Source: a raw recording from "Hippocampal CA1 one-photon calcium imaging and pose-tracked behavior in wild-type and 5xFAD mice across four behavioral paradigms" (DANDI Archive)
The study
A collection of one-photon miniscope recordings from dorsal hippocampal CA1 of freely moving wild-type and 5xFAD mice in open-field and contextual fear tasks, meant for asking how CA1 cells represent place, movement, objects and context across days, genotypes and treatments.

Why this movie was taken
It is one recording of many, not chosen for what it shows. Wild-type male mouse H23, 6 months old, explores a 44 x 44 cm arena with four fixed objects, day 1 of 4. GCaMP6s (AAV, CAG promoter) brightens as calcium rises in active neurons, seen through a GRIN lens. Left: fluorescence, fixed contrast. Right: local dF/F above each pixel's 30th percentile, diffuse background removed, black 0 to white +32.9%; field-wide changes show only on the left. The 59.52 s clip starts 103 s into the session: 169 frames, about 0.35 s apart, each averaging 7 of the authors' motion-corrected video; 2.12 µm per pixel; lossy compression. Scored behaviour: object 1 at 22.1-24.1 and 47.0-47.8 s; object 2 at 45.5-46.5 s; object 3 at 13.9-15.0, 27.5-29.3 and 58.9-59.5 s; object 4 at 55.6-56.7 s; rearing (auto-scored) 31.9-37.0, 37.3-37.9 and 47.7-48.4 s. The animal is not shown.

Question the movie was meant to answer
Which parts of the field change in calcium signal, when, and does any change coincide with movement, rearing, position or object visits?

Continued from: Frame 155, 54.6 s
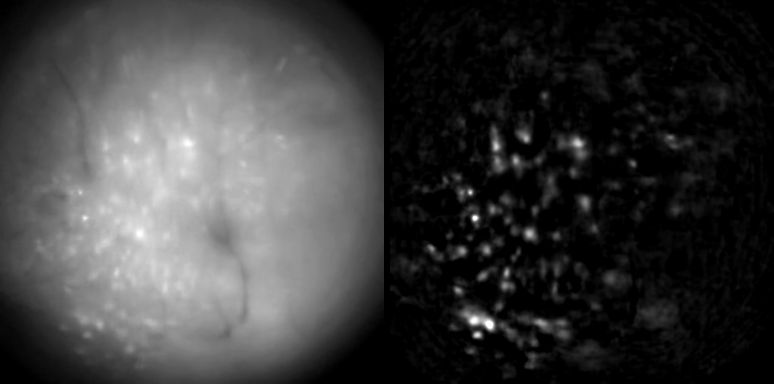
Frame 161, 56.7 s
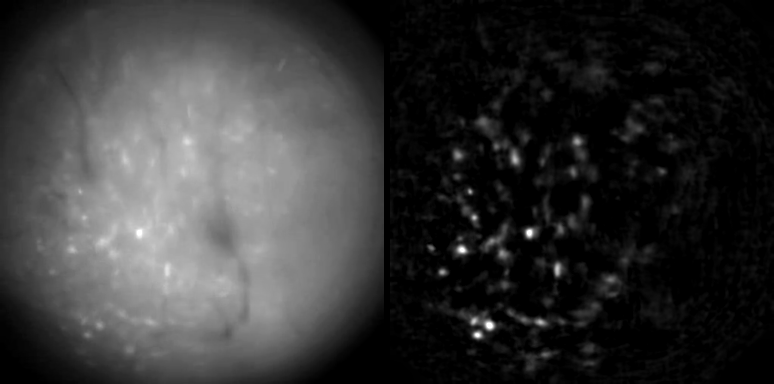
CA1 builds its ensemble to a peak just before object 4 contact (55.6-56.7 s), then lets most of it decline while the mouse is at the object. The central soma brightens sharply at 54.9 s, saturates and is still strong at 56.7 s, probably through continued bursting. An upright source below it rises alongside, peaks around 55.3 s and then fades; its thin downward tail could be a dendrite. An arch of neighbours in the lower cluster follows at 55.3 s and is weak by 56.7 s.

During contact, the strongest upper source, the long-active soma in the former hook and the haze around the lower-edge pair dim gradually, though the pair's compact cores persist. Raw glow falls too, consistent with less neuropil and out-of-focus activity. Gains are few: one upper soma, already rising, peaks near 55.6-56.0 s, and a few outer somata strengthen by 56.7 s.

This timing fits approach, place or slowing better than a response started by touching the object, but the path is unseen.

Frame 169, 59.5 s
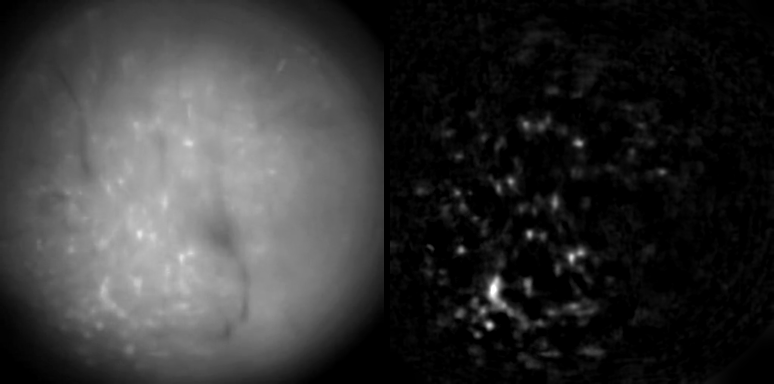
CA1 clears most of the object 4 ensemble, then recruits a new one before the mouse reaches object 3 at 58.9 s. The central soma, the upright source below it and the strongest outer soma dim gradually, as expected when bursting slows and calcium is cleared. One of the lower-edge pair stays bright until about 58.5 s.

New activity begins about a second before contact. A small group beside the thick vessel's head starts at 57.7-58.1 s and is strong by 58.5 s. In the lower cluster a curved source is barely present at 58.1 s, strong at 58.5 s and saturated by 58.8 s, just before contact, and it eases slightly by 59.5 s. It spans several soma widths and raw fluorescence rises there too, so adjoining somata or a soma with processes probably fired. Small sources beside it and above the central soma stand out by 59.2 s, around contact. The vessels do not sharpen, so these gains are not explained by focus.

Across the three object 3 visits, activity keeps no consistent timing relative to contact, and the patterns during the visits do not resemble one another, so approach, place or speed remain as plausible as object coding.

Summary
CA1 represents experience through small, changing sets of bursting pyramidal neurons, and GCaMP6s reports each burst as a fast rise and a slower fade while calcium is cleared. Activity turned over continuously, mostly on the thin-vessel side and centre, with few cells at the far edge: patterns 2 s apart resembled each other only partly (correlation about 0.4) and those 5 s apart hardly at all. Staggered recruitment came at 17.7-20.9 s, a dense group formed around object 1 contact (21.6-24.1 s), and new cells appeared during the second object 3 visit (28.3-29.4 s). Two sites surged far above the rest. One fired at 19.5-25 s as a lobe of a short bar and again at 47.5-51 s; the other surged at 31.9 s and kept re-firing for about ten seconds. A further ensemble peaked near 55 s, before object 4, and a curved source saturated at 58.8 s. Raw fluorescence also rose and fell together over the whole field, far edge included, peaking at 23.4 and 54.6 s and lowest near 36 s. Neuropil and out-of-focus activity probably dominate this, but blood volume or light delivery could contribute. Focus changes were small.

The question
The movie answers this partly. Where and when calcium changed is clear: most strong transients arose on the thin-vessel side and centre, in staggered local steps. Movement: the whole field was dimmest during the long, nearly stationary spell at 32-42 s (2-5 cm/s), about 8% below the rest of the clip, but over the clip brightness followed speed only weakly, and the area of locally active cells did not follow it. Rearing: intense sources surged near the rears at 31.9 and 47.7 s, but at different sites, both active before the rear was scored. Objects: ensembles often began before contact, as at objects 3 (26-27 s) and 4 (54.6-55.3 s), and the first object 3 visit (13.9-15.0 s) was the quietest time. Repeat visits to objects 1 and 3 did not recruit similar overall patterns; one site did fire strongly around both object 1 visits. Position: only centre, wall and corner are scored, so place coding cannot be tested. Coincidence is visible; coding is not established.

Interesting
1. One site fired near maximum around both object 1 visits (19.5-25 s and 47.5-51 s) and at no other time. It could belong to a cell with a place field near object 1, or an object cell. It began almost 3 s before the first contact and half a second after the second, which suits place. I am confident of the shared site, fairly confident that one cell took part both times, and unsure of meaning with two visits. Aligning the extracted cell to position over the whole session, then moving the object, would test this.

2. Field-wide fluorescence sank while the mouse was almost still and rearing. In another recording of this mouse it was likewise higher while moving, and most brief rears did not lower it, so low locomotion fits better than an upright posture. My confidence in the dimming is high, in its neural origin moderate. A calcium-independent reference channel and frame-by-frame speed would separate neuropil from blood and light.

3. The central source at 31.9-41.8 s dimmed and recovered several times, suggesting repeated bursts. In other work, large prolonged calcium events can found new place fields, but many equally strong ones do not (PMC12483510). I am fairly sure of the re-firing, unsure of its role. Following this cell on later passes through the same place would show whether a field formed.

